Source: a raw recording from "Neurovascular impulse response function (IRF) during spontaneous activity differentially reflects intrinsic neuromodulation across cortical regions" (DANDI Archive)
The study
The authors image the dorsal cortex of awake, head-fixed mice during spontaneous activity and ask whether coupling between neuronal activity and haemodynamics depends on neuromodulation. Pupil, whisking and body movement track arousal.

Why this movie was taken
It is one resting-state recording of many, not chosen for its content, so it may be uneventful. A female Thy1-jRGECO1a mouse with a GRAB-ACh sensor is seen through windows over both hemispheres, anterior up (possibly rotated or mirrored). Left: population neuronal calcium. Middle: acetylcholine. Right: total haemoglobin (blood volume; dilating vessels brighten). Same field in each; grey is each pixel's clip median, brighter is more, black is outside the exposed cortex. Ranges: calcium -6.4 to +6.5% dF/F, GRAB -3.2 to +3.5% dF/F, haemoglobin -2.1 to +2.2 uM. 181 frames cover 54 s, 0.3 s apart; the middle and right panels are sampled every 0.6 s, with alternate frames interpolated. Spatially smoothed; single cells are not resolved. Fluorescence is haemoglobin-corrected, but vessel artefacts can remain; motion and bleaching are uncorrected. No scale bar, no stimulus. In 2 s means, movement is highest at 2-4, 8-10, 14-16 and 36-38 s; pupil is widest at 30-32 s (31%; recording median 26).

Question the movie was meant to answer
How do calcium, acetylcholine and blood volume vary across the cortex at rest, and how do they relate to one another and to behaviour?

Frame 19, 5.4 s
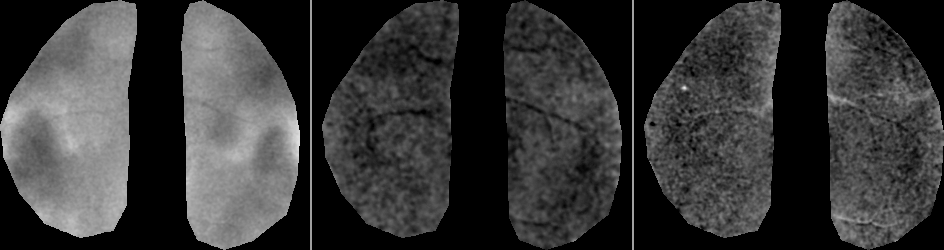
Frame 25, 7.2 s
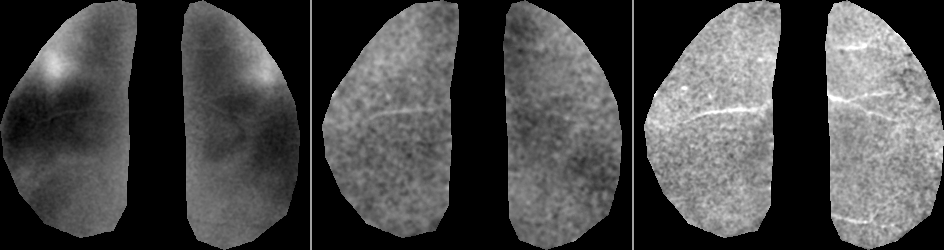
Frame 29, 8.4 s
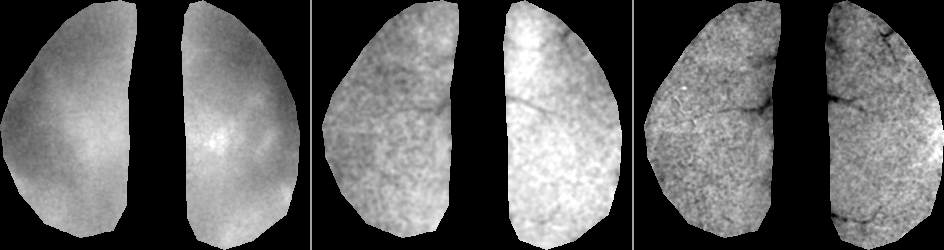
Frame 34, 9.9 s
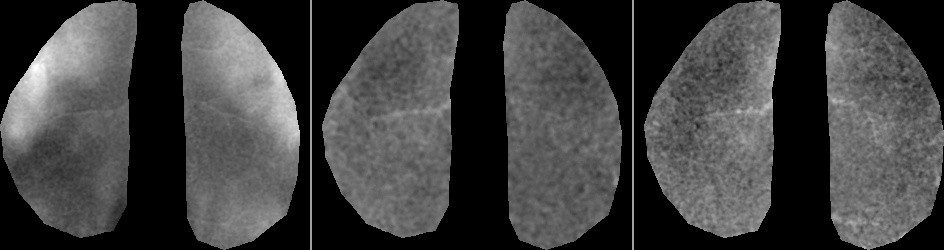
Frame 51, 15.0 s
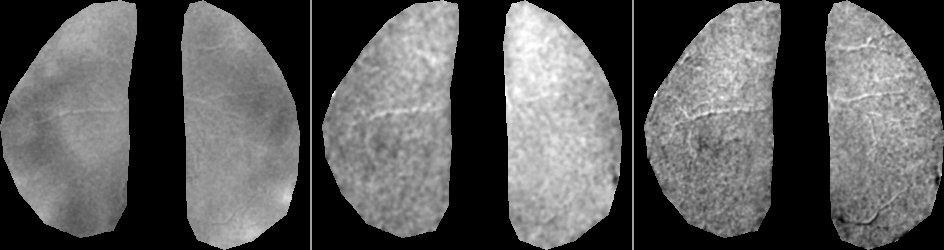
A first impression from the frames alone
Acetylcholine level may set how patchy the calcium map is, not just how high it is. Seen: calcium is relatively uniform when GRAB is high at 3.0, 9.0, 15.0, 30.0 and 33.6 s, but strongly patterned when GRAB is near or below median at 6.0, 7.2, 10.8, 28.2, 31.8, 34.5, 35.4 and 42.6 s. Exceptions are visible: 13.8 s has a strong focus with high GRAB, 30.6 s is a regional pause with high GRAB, and 5.4 s has low GRAB with modest contrast. Known: cholinergic arousal reduces slow synchronous cortical fluctuations. Inference: brief acetylcholine rises may flatten mesoscale patterns within about a second, a relation that correlating regional means would miss.

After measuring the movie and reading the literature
Cortical calcium map flattens when acetylcholine rises
In 3 of 4 resting mice, the patchy pattern of nerve-cell activity across the cortex tended to even out during brief rises of an acetylcholine signal, probably because both follow short bouts of arousal; whether acetylcholine causes it was not tested.

What could not be tested comes first. No manipulation, mutant sensor or noradrenaline signal was available, behaviour came only as 2 s means, and each recording is a 54 s excerpt. So the claim that acetylcholine 'sets' the patchiness of the calcium map is untested. Where partly testable it is mixed: after regressing movement, whisking and pupil, only one of four mice, in both its runs, keeps an individually significant relation.

What is seen is simpler. In the main movie, the spatial spread of calcium correlates at -0.46 with cortex-wide GRAB-ACh using measured samples only, or -0.36 after removing the sensor's blood-vessel imprint. The first reader's frames are as described, exceptions included, but overstate a roughly 20% difference as two-fold. It repeats in three of four other acetylcholine recordings, making three of four mice, and is absent in Thy1_110, where one arousal burst raises acetylcholine and patchiness together. Pairing one movie's acetylcholine with another's calcium gives zero on average.

Could processing have made it? Widefield averaging hides single cells, so 'flat' means regional averages only. Subtracting the clip median could favour ordinary-looking frames, but a baseline from the other half of the clip keeps the effect in the same four recordings. A baseline-free frame difference keeps it in three and loses it in Thy1_153 (-0.04).

Local fluctuation in time falls with acetylcholine at least about as strongly as spatial spread does, while fluctuation of the cortex-wide mean does not. Patchiness here is therefore mostly the size of local swings. This suits known arousal desynchronisation: a fidget or whisk raises acetylcholine and quietens the regional swings of rest. The hemisphere with more acetylcholine is not the flatter one, which argues against local action, although the hemispheres differ little. Also awkward for a pure movement account, patchiness does not track movement well in every recording, and pooled over mice a small relation remains after behaviour is regressed (-0.17, p=0.003). Coarse behavioural sampling may leave that remainder.

The nearest paper opened, PMC7758730, already shows cortex-wide calcium fluctuations shrinking in engaged mice; PMC3540901 describes basal-forebrain desynchronisation, and PMC13251989 shows acetylcholine rising after facial movements. What is left is the spatial readout aligned with measured acetylcholine. Lohani 2022, the likeliest precedent, could not be opened, nor was the source paper found. This is a real, modest illustration of a known effect.

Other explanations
1. Acetylcholine itself flattens the map. The needed tests (fine-grained movement matching, cholinergic manipulation, mutant sensor, noradrenaline) could not be run. For: vessel-corrected partial after movement, whisking and pupil at -2, 0, +2 s is -0.25 (p=0.04) in main and -0.46 (p<0.001) in its sister run; pooled mouse mean -0.17, p=0.003. Against: individually not significant in Thy1_207 (-0.19, p=0.12), Thy1_153 (-0.12, p=0.30), Thy1_110 (-0.01). Adding mean calcium and haemoglobin leaves main at -0.19 (p=0.14) and Thy1_153 at -0.07, but the sister run at -0.44 and Thy1_207 at -0.33 (p=0.005). Split by movement, it vanishes in high-movement Thy1_207 (-0.04) and low-movement Thy1_153 (0.00). Left-right ACh difference does not predict left-right SD difference in any recording (+0.01 to +0.22). About 10%.
2. Shared ~4 s rhythm: ACh period 3.9 s in main, and SD is positively related to ACh 1.2-1.8 s later (+0.33, +0.42, +0.21 in main, sister run, Thy1_207) but not in Thy1_153; the relation is mostly fast in Thy1_211 and mostly slow in Thy1_207 and Thy1_153. In the positive recordings the level coefficient is larger than the derivative coefficient, narrowly so in Thy1_207. About 8% as the whole account.
3. Haemoglobin leakage. GRAB shows vessels (slope about 1) and correlates with HbT at 0.62; full HbT regression leaves -0.33, -0.38, -0.30, -0.28. About 4%.
4. Chance, frame picking, clip-median baseline. Rejected as a full account; about 1%.

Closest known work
Nearest opened: PMC7758730: widefield calcium shows 3-6 Hz fluctuation globally reduced in engaged mice. Same: cortex-wide fall of fluctuation amplitude with state. Differs: temporal power, task, no ACh measured. Left as new: the fall read off as spatial spread and aligned to a measured ACh transient at sub-second lag.
PMC3540901 (opened): basal-forebrain stimulation desynchronises cortex. Same direction, causal; EEG, not maps.
PMC10089924 (opened): less 2-10 Hz power in high arousal; concerns noradrenaline and astrocytes.
PMC13251989 (opened): ACh rises after facial twitches and whisks, fluctuates at 0.1-1 Hz; photometry, no calcium maps.
PMC10238096 (opened): cholinergic axons carry a broadly shared movement/arousal signal; no map spread.
PMC11177117 (opened): same two indicators; regional correlation only.
PMC10015011 (opened): wave patterns from anaesthesia to wake. PMC11209646 (opened): voltage against pupil.
Lohani et al. 2022 (PMC10661869), dual cortical activity and ACh imaging: tried, not in the open collection, the likeliest direct precedent and unread.

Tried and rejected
Haemoglobin crosstalk, pixel noise, clipping, interpolated frames, autocorrelation, frame selection, mean calcium and a fixed high-ACh map do not explain it. Excerpt baseline: replacing the clip median by the other half-clip's mean gives -0.30, -0.45, -0.47, +0.04, -0.34; a baseline-free frame-difference SD gives -0.33, -0.37, -0.37, 0.00 but only -0.04 in Thy1_153. Excluding Thy1_110's 13-21 s burst moves its r only to -0.16. Halves of clips agree in main (-0.31, -0.43) and sister run, less in Thy1_207 (-0.57, -0.22) and Thy1_153 (-0.40, -0.12). In 2 s bins the sister run is only -0.18. Blockade movie: SD vs movement -0.26, 27 bins, no ACh.

